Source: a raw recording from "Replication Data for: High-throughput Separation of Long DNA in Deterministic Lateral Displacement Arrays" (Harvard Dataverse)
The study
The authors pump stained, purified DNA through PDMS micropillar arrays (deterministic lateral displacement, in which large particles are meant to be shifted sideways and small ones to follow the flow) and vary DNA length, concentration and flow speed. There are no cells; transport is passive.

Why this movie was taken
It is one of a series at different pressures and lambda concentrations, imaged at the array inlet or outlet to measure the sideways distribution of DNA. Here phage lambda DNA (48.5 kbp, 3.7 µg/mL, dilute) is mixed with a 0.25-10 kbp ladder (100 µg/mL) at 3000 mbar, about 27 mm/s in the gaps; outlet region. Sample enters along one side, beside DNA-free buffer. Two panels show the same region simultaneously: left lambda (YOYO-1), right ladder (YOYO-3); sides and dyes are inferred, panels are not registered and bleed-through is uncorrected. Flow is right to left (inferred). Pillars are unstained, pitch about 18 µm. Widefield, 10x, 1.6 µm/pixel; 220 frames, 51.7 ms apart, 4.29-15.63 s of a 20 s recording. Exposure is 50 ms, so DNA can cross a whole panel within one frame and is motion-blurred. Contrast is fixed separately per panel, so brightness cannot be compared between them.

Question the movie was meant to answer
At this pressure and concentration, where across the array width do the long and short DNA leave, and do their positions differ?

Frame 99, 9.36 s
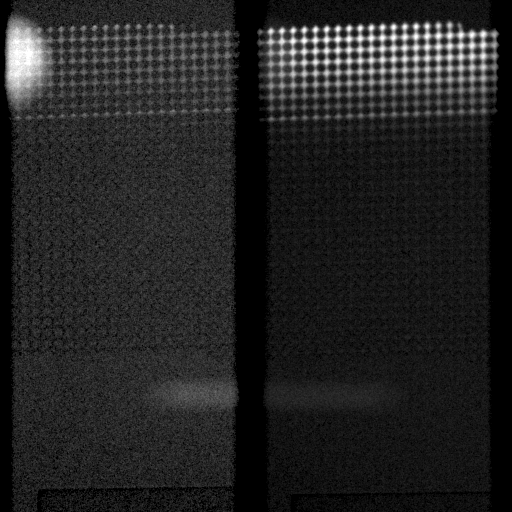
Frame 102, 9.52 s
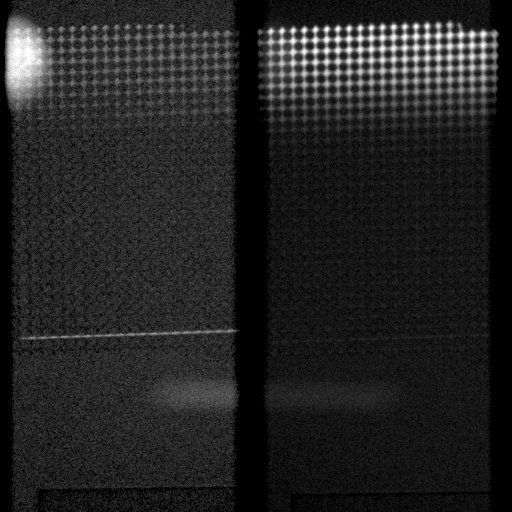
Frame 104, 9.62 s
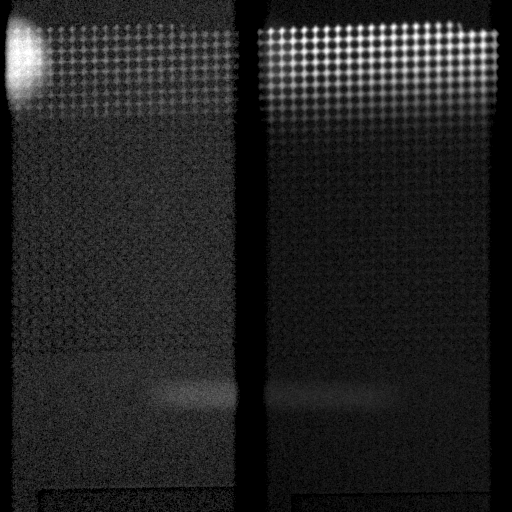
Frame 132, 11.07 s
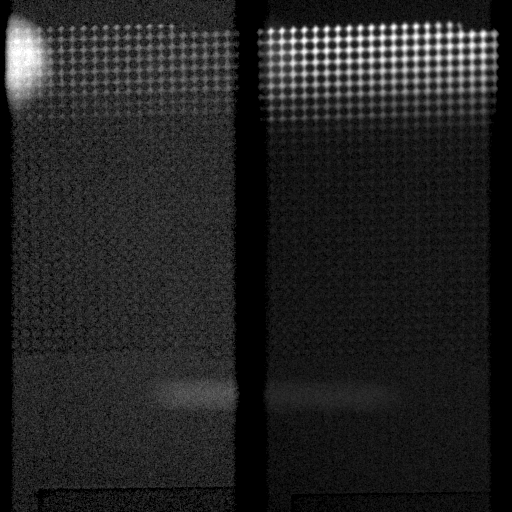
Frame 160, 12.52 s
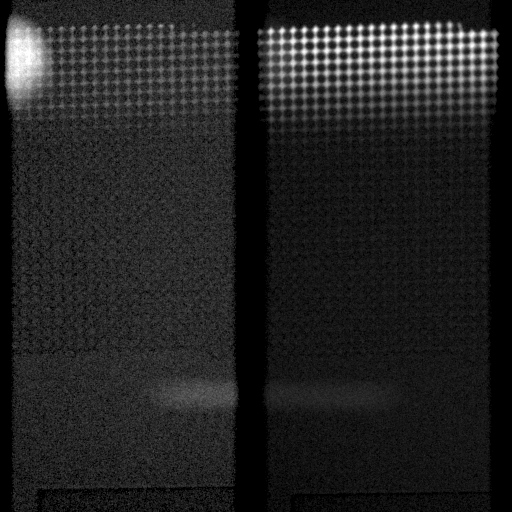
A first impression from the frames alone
Three bright compact objects exit in a band much narrower than the sample stream they presumably entered from. Frames and notes: single streaks at 9.21, 9.52 and 15.58-15.63 s leave within about three rows of each other, although their brightness differs more than 20-fold and does not rank with lane. Bulk lambda is almost undisplaced. Established: a fully bumped particle shifts one row per 50 pillars whatever its size, so an object entering anywhere in a roughly nine-row stream should keep that nine-row spread at the outlet. Inference: the narrower exit band suggests that the far edge collects bumped objects, or that they enter from a small part of the stream or a fixed upstream source. With only three objects, chance is not excluded. At a pressure where ordinary coils barely separate, a rare class of object appears to be fully bumped.

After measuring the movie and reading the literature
Rare bright objects leave at the array's edge
In a fast-flowing DNA-sorting device, three of three rare bright objects seen outside the sample stream left in three neighbouring lanes near the far wall, roughly where the device's geometry would send anything pushed sideways all the way, although where they entered and what they are was not seen.

What could not be tested comes first: no inlet movie, buffer-only run, filtered sample or DNase control was available, so the objects' entry lanes, cause and composition are unknown.

What is seen is solid. In the dilute 3000 mbar run the bulk lambda DNA stays near the sample side, yet three of three objects detected outside the stream leave in three consecutive lanes, the last three full gaps before the far wall. A sign-flipped search finds nothing. Injected copies of the faintest object are recovered 20/20 in each of the 19 lanes nearest the wall, so the empty middle is real; inside the stream such an object would be missed. Median subtraction, smoothing and contrast scaling cannot create streaks that follow lanes and continue across two frames. They do compress the brightest one, which is saturated, and the 11 s excerpt limits the count: the full 20 s recording may hold more.

A special source is not required. The array is built so that full displacement spans it from side to side; over 22.9 mm that is 25-26 of about 30 lanes. Entries from any sample lane would therefore be squeezed into the last few. The reader's premise that a nine-lane spread must survive is wrong, and even under it three objects fall within three lanes 19% of the time. A wall-capped model puts all three in the observed region, whereas random placement across the buffer side does so with P = 0.005, a comparison made after seeing the data.

Some results go against this reading. The model expects 67-82% in the last lane, but only one of three is there (P = 0.09-0.26 for at most one; 0.04-0.06 for one in each lane). One stream transient nearly as bright as the second object is not displaced. In the 1000 mbar movie of the same dilute sample, the single object outside the stream is mid-array, not at the edge. The 500 mbar movie has four far-side passages 1.5-4.4 lanes from the wall, but bulk DNA nearly reaches there.

The objects are probably stained aggregates: right/left ratio 0.06-0.11 in all three, against 0.43-1.56 in twelve stream transients, and hundreds to thousands of lambda equivalents even for the faintest under wide assumptions. DNA and dye solutions were not filtered. Debris shed on the buffer side remains possible.

The nearest paper opened is the source, PMC9611613, which states the displacement design but, in the text read, not these objects. What remains new is small: three rare objects at the edge in one recording.

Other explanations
(1) Chance narrowing from a nine-lane spread: P = 0.19 for three objects, so a band narrower than the stream is not established; this does not explain the far-edge position. (2) Debris shed upstream or carried on the buffer side, never displaced: not excluded, about 25%; it would also avoid the missing pile-up in the last lane. Against: buffers were filtered at 0.2 um. (3) Entry from a small part of the stream or a fixed source: not needed but not excluded; it fits three lanes without pile-up, about 15% (overlaps with 1-2). (4) Single lambda coils or short concatemers: against, by brightness and heating at 65 C; under 5%. (5) Imaging or processing artefact: under 2%; streaks follow lanes, continue across two frames and have a dimmer right-panel copy. (6) Lift away from the wall keeping objects out of the wall slit: untestable, about 5%.

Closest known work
Nearest: PMC9611613 (opened; source paper). Same: device, sample, and the statement that fully displaced particles cross from side to side. Different: reports averaged bulk distributions. Left as new: only that three rare bright objects leave at the far edge in one dilute 3000 mbar recording. PMC11506467 (passages opened): boundary correction in DLD; gaps and critical diameter deviate at channel edges and particles can block there; cells, not rare bright objects in DNA samples. PMC10893274 and PMC10603618 (search abstracts only, not opened): collective DNA waves in pillar arrays. PMC6288093 (abstract only): cascaded DLD for bacteria and blood.

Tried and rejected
Searching for fainter far-side streaks by row average and by a local 30 px window found none in the main movie; injection shows the search works outside the stream and fails inside it for the faintest type. My earlier statement that the geometry predicts the exact lanes was narrowed: it predicts the band but also a pile-up in the last lane that is not seen. My earlier single figure of about a thousand and over ten thousand lambda equivalents was replaced by the ranges in a check. Treating stream transients as the same class was rejected on right/left ratio (12 of 12 higher), but they sit on a bright ladder stream, so co-moving ladder could raise the ratio. Straight lane-following was rejected as proof of bumping: about 20 pillars are in view and the period is 50. Pooling movies to test band width was rejected: conditions differ.

